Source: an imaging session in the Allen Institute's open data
# A motor cortex neuron that answered the reward it was meant to earn

In this session one neuron in a mouse's motor cortex was wired to a water spout. Whenever the cell brightened, the spout stepped towards the mouth. Over 16 minutes the mouse went from winning 6% of trials to winning 79%, which looks like a clear case of a brain learning to control a machine.

The neuron did almost none of the work. It stayed nearly silent while the mouse waited, and burst about a fifth of a second after the water came. The spout was moved mostly by measurement noise, which crossed a threshold that was lowered as the session went on.

That accident makes the session useful. The spout crept forward at moments the mouse could neither choose nor predict, so the neighbouring cells can be seen reacting to an approaching reward with little confusion about cause and effect. They responded to single steps, peaked in a fairly stable order as the spout closed in, and began each trial in a state that reflected the one before.

## The circuit and the task

The cells lie 125 µm deep in primary motor cortex, at the top of layer 2/3. Excitatory neurons in this layer receive input from sensory cortex and thalamus, excite each other, and drive the deeper cells that send commands out of the cortex. In this four-month-old male they carried GCaMP6s, a protein that brightens for a second or so after a neuron fires. Activity is given here as a percentage change from baseline brightness.

The experimenter picked 29 cells, which were imaged about 19 times a second. Twenty-five showed clear activity during the task. The other four stayed almost flat and serve as a measure of the background glow from surrounding tissue.

Each of the 63 trials began with the spout pulling back and a tone. One cell, the conditioned neuron, then had 10 seconds to bring the spout 6 mm closer, in nine steps. If it succeeded, a lick released water. This happened 28 times.

After every trial the rig ran a blue-light pulse of about 2.3 seconds, during which the cells could not be seen. It came straight after a miss, or about 2.4 seconds after water. The log calls it photostimulation, but the records do not name the virus the mouse had received, so what the light did to the circuit is unknown. So is the mouse's earlier training.

The usual result is known from other work. Across 78 sessions in ten mice, Daie and colleagues (2026, preprint) found that the conditioned neuron roughly doubled its activity within 40 trials. Brief bursts moved the spout most of the way in the last second before reward. Here that second held, on average, only two of the nine steps.

## 1. The conditioned neuron fired after the water

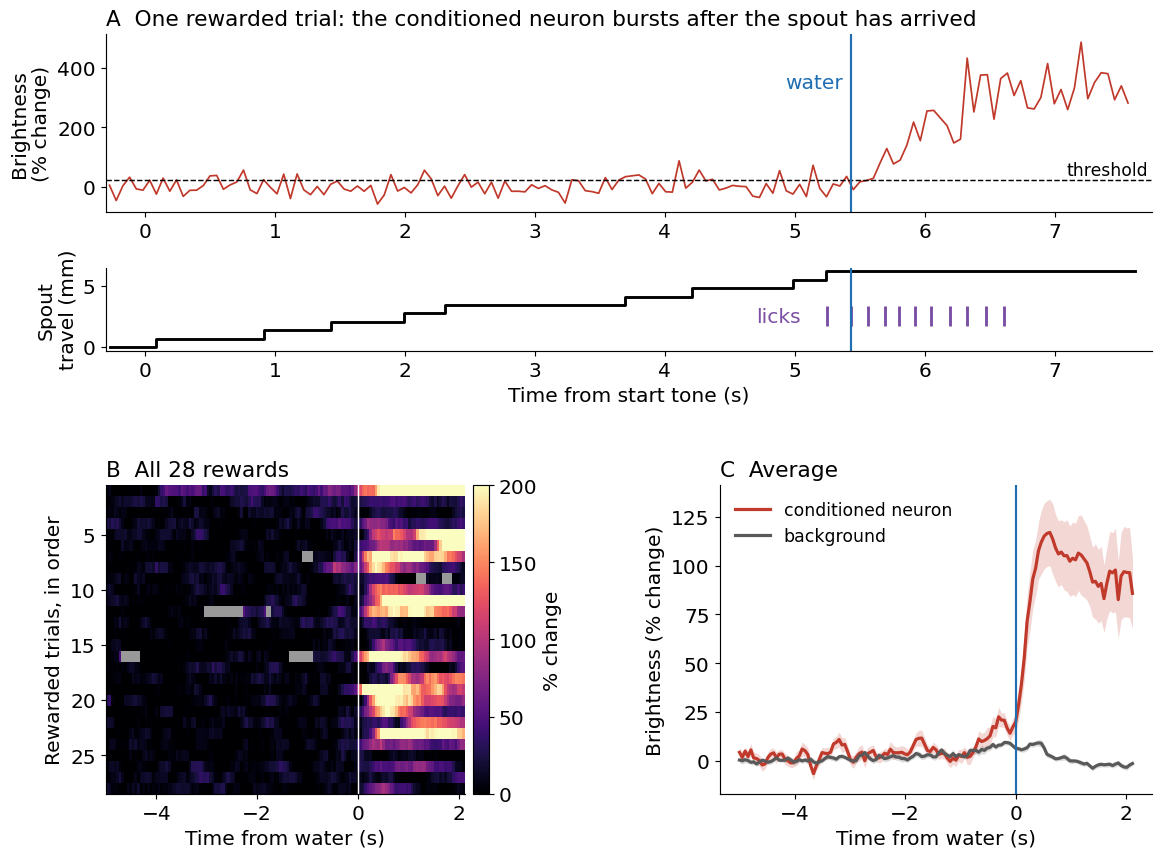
The conditioned neuron was healthy and capable of large signals. Its average brightness rose by 117% after water, reaching half of that in 0.2 seconds and peaking at 0.6 seconds. A burst accompanied 24 of the 28 rewards, although its size varied widely.

It rarely burst at any other time. Of its 26 bursts during the task, 23 began between 0.6 seconds before water and 2 seconds after. In about eight minutes of waiting, leaving out the last second before each reward, it burst three times, or 0.4 times a minute. In a seven-minute recording before the task it had burst three to four times a minute. The cell was therefore roughly ten times quieter during the very period in which it was needed.

Licking alone did not bring on the burst. On 18 trials the mouse licked the dry spout for more than half a second before water came. The cell was typically 12% above baseline during those licks and 100% above it once water flowed. The background glow fell after water while the cell rose, and the brain shifted by only about a micrometre, so neither is a likely source.

The bursts would have been ample for the task. Had they come during the wait, 16 of the 28 would have driven the spout the whole way, typically in 0.7 seconds.

The cell probably receives input tied to drinking: the feel of water, the click of the valve, swallowing, or a change in tongue and posture. This session cannot separate these from each other, or from the spout's final step, which typically came only 0.16 seconds before water. Responses to reward are known in several cell types of mouse motor cortex (Lee and colleagues, 2022).

## 2. Success followed the threshold, and the cell did not change

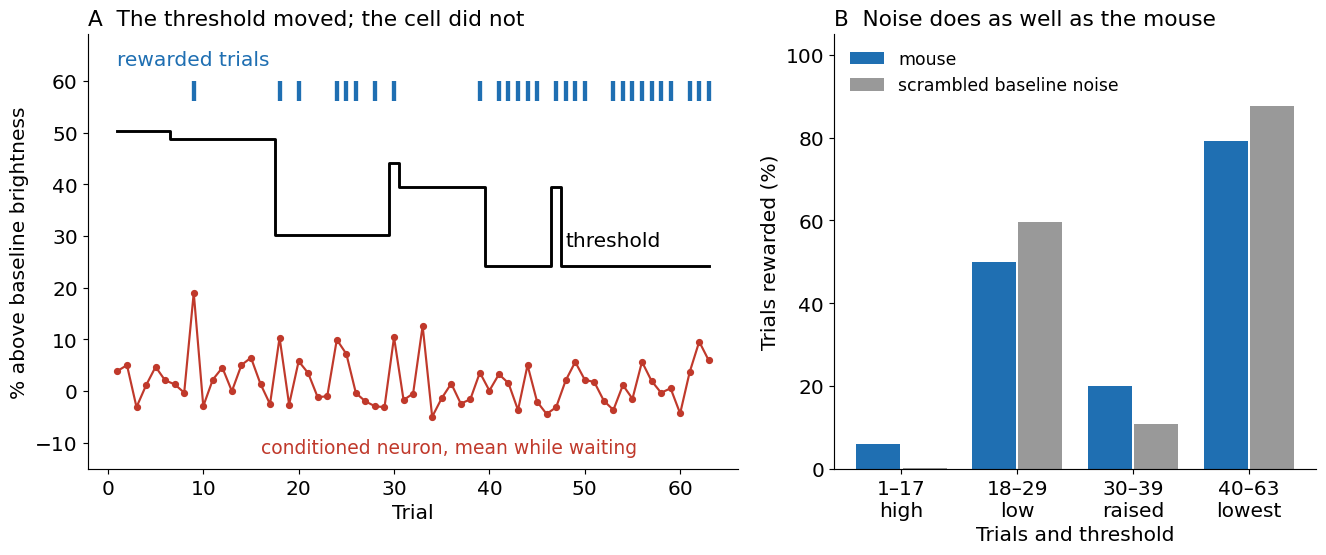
While the neuron was quiet, its measured brightness still flickered by about 25% from one image to the next. This flicker was not the signature of firing. A calcium signal outlasts many images, and after water successive images were strongly correlated (0.87). During the wait they were almost independent (0.06), as expected from the random arrival of photons. Only about ten of the 436 spout steps came during a detectable burst.

The threshold for moving the spout began about 50% above baseline and ended 24% above it, well inside the flicker. The mouse won 1 of the first 17 trials. The threshold dropped, and it won 6 of 12. The threshold was raised, and it won 2 of 10. The threshold dropped again, and it won 19 of 24.

Noise alone reproduces this history. Brightness values from the quiet first seconds of trials, scrambled in time and fed to a model of the spout, earn 29 rewards, with a likely range of 24 to 34. The mouse earned 28. Meanwhile the cell's mean brightness during the wait changed by −2 ± 3% between the first and last of these blocks (95% interval). Its response to water did not grow either.

The cell was not wholly irrelevant. It was visibly active during the approach on the first rewarded trial, the only win under the highest thresholds, and a few later trials had a step during a burst. It also brightened by about 12% in the last second before water, although the background rose by nearly as much. Isolated spikes could be hidden in the flicker.

Why did it not learn? One guess is that there was nothing to reinforce. Learning from reward requires some variation in activity that makes reward more likely. Here water came whether or not the cell had fired, and the cell's own bursts followed the outcome. The blue light is another candidate, and with no light-free trials it cannot be ruled out.

## 3. Neighbouring cells registered each step and the distance covered

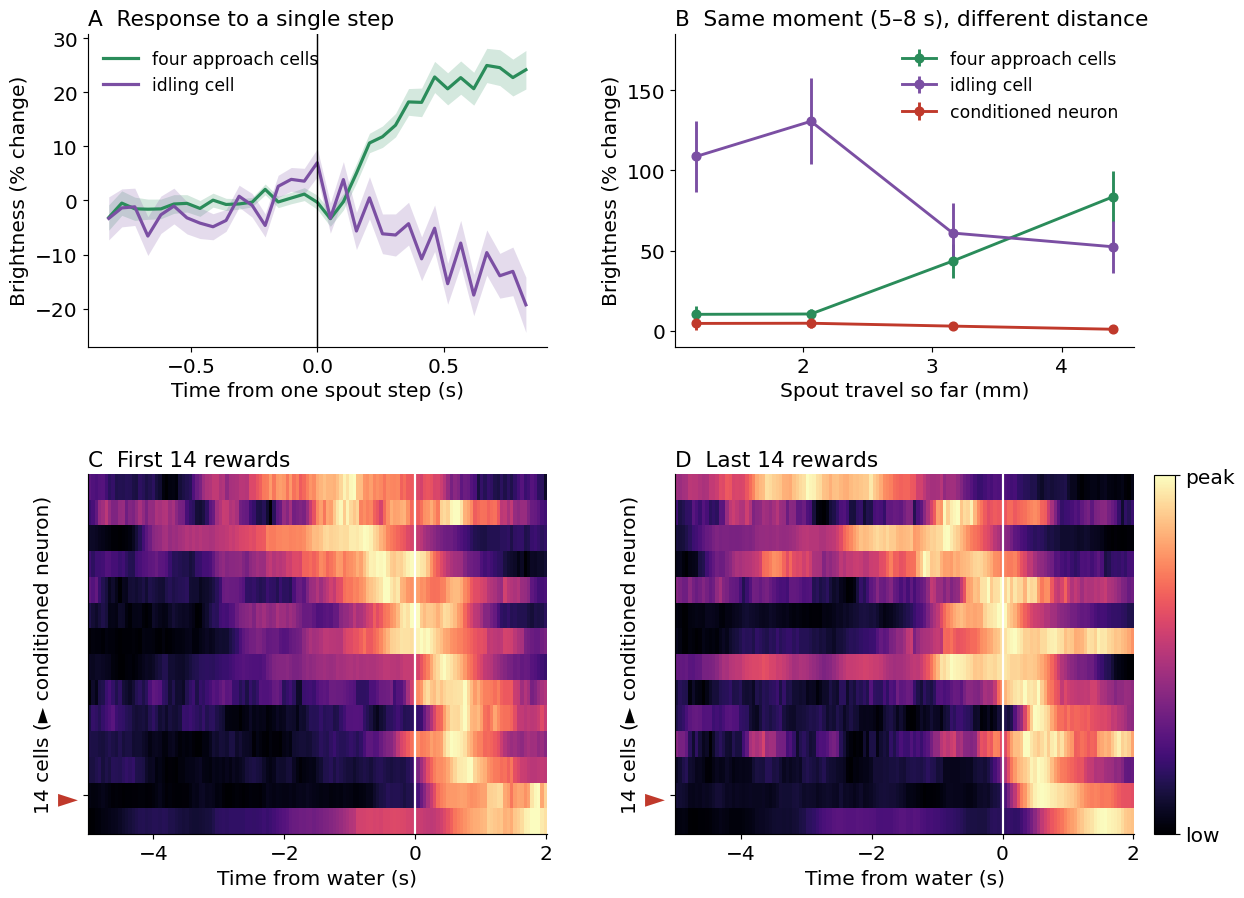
Of the 24 other active cells, about nine brightened after a spout step by more than the background did, and three dimmed. Several of these changes were only a few percent. Four cells, called approach cells here, rose by 11 to 33% on average after a single step of 0.7 mm. They were flat beforehand and began to rise about 0.15 seconds afterwards (panel A). They followed the spout and did not lead it.

Their activity also built up with the distance covered. Because the spout moved at a different pace on every trial, distance can be separated from elapsed time. Between 5 and 8 seconds after the tone, the clearest approach cell was 1% above baseline if the spout had made three steps or fewer. It was 124% above baseline if the spout had made six or more. The conditioned neuron was flat in both cases (panel B). All these comparisons end before the tongue first touched the spout.

In a closed loop the causation could run backwards: an aroused cortex glows, the glow crosses the threshold, and the spout advances. But all four approach cells also followed the part of the spout's progress that was due to fast flicker alone.

Brain movement is a harder rival to dismiss. About ten cells rose with distance covered and two fell. Once small shifts of the brain were allowed for, only the four approach cells and one or two falling cells remained. The true number probably lies in between, since a mouse that braces for water moves its brain and recruits its motor cortex at the same time.

The likely route is sensory. In the published version of this task, a pole on the spout touches the whiskers, and the motor may also be audible. The cells could be reporting that input, or the movements the mouse makes in reply, including licks that fell short.

## 4. Cells peaked in a fairly stable order

Fourteen of the 25 active cells changed reliably as water approached or arrived, and their average signals peaked at different times (panels C and D above). The earliest peaked about 2 seconds before water. Five more peaked during the final second, as licking began. Seven, including the conditioned neuron, peaked between 0.2 and 0.7 seconds after water, and the last at 1.8 seconds.

Some cells faded as others came on. Three that were active during the approach had fallen to about a quarter of their earlier level 1 to 2 seconds after water, while five cells rose. Two of the three began to fade at the first lick, without waiting for water, and the clearest approach cell had already lost half its signal when the water came. The conditioned neuron belongs to the drinking end of this sequence. Had an approach cell been wired to the spout, each step might have helped to trigger the next.

The order was similar for the first 14 rewards and the last 14. The rank correlation of peak times was about 0.8, and the typical peak moved by 0.3 seconds. Single trials followed the average order more loosely (about 0.5). The order probably reflects the succession of approach, licking and drinking, and need not mean that one cell drives the next.

Across all 25 cells, the shape of the response around water had a median correlation of 0.70 between the halves, against zero for mismatched cells. Its size could change more. Two approach cells lost about half or more of their activity, both before and after water.

The mouse's own timing also shifted. Its first lick led the water by a median of 0.44 seconds over the first 14 rewards and 0.84 seconds over the last 14, a modest trend (p = 0.02). It may have been learning to anticipate the spout even though it had not learned to move it.

## 5. The busiest cell at rest was quietened by the tone and the spout

One neuron, called the idling cell here, behaved in the opposite way to the approach cells. It was clearly above baseline for 91% of the seven-minute recording before the task. During the first six trials that figure collapsed to 4%. It then recovered, to about half of the time from the eighteenth trial onwards.

The same pattern appeared within trials. The cell dimmed after the tone and fell by about 11% after an average spout step. Once it had recovered, it was active late in a trial 78% of the time if the spout was still far away, and 37% of the time if the spout was near. It was the only cell whose activity grew with waiting time once distance was taken into account.

The cell did not simply mark stillness, since it was also active about half of the time while the mouse drank. One guess is that local interneurons inhibit it when something alerts the mouse. Its silence in the opening trials would then reflect the arousal of starting the task. The conditioned neuron, also quieter while waiting than before the task, may be under similar restraint. No measure of pupil or body movement was available to test this.

## 6. Each trial began with a trace of the last

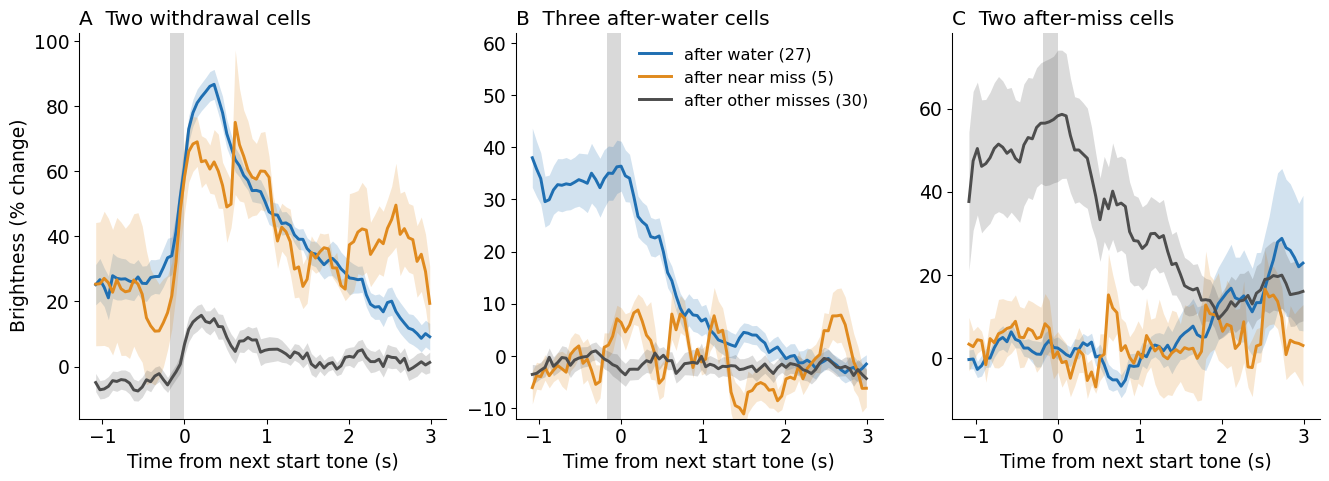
In the second before a new tone, about 7 seconds after any water, ten of the 25 cells still differed according to whether the last trial had been won. Most of them were brighter after a win. This held after allowing for the fact that wins were more common late in the session.

It is tempting to call all of this a memory of reward. Five near misses, in which the spout made eight or nine steps but gave no water, suggest that it is a mixture.

Two cells responded strongly as the spout pulled back (grey band) and the tone sounded. They stood 70% above baseline after a win and only 11% above it after an ordinary miss. After near misses they reached 63%, almost the same as after water. These withdrawal cells, which also rose a little after forward steps, seem to register a spout moving close to the face, whether or not it paid.

Three other cells did depend on water. Before the tone they were 33% above baseline after a win, and at baseline after both kinds of miss. The signal varied in size, and was strong after 11 of 27 wins. The tongue rarely touched the spout by then, though mouth movements that missed it would have gone unrecorded.

A last pair, alike enough that they could be two parts of one neuron, was active after hopeless trials. It was strongly active after 9 of the 19 misses in which the spout made five steps or fewer, and after none of the 27 wins.

The blue light followed wins and misses alike, so it cannot by itself explain these differences. Eleven similar interruptions before the task left no reliable change in any cell.

Separate layer 2/3 cells that report success and failure are known from mice reaching for food (Levy and colleagues, 2020, as described by Lee and colleagues). This session suggests that similar differences can arise when the animal has almost no control over the outcome. It also shows that some apparent outcome signals may reflect only where an object was left. The groups are small and were picked out after seeing the data, so the three-way split is provisional.

## 7. A few cells gave away the last outcome, but distance was harder to read

The 24 neighbours together identified the previous outcome on 94% of trials set aside for testing, using the first second after the tone. They reached 89% using only the second before it. Because wins clustered late, the trial number alone gave about 76%, but the cells were also right on the trials that went against this trend. One cell picked at random typically gave 55%, five gave 81%, and ten gave 85%. The two withdrawal cells alone gave 85%, so part of this signal may concern the spout and not the water.

The spout's position from moment to moment was much less legible. From 2 seconds after the tone until the first lick, all 24 cells explained 18% of its variance on unseen trials, against 21% for elapsed time alone (46% over the whole wait). Cells and time together explained 40% in that window, so the cells carried information that a clock did not. The approach cells supplied nearly all of it, and three of them each reached 12 to 15% alone. The conditioned neuron, nominally in charge of the spout, explained none.

Few cells were left out of the task altogether. Besides the four that stayed flat, at most two showed no reliable link to the tone, the steps, the distance, the water or the previous outcome. Because the cells were chosen by hand, these fractions probably overstate how much of layer 2/3 takes part.

## What this session shows

In this one mouse, cells at the top of motor cortex closely followed a task that they were not controlling. They marked the tone, the advances of the spout, the arrival of water and the ending of the previous trial. The conditioned neuron kept its place near the end of the sequence around water in both halves of the session. Whether a stricter threshold, more time or the absence of blue light would have moved its bursts to before the water remains open.

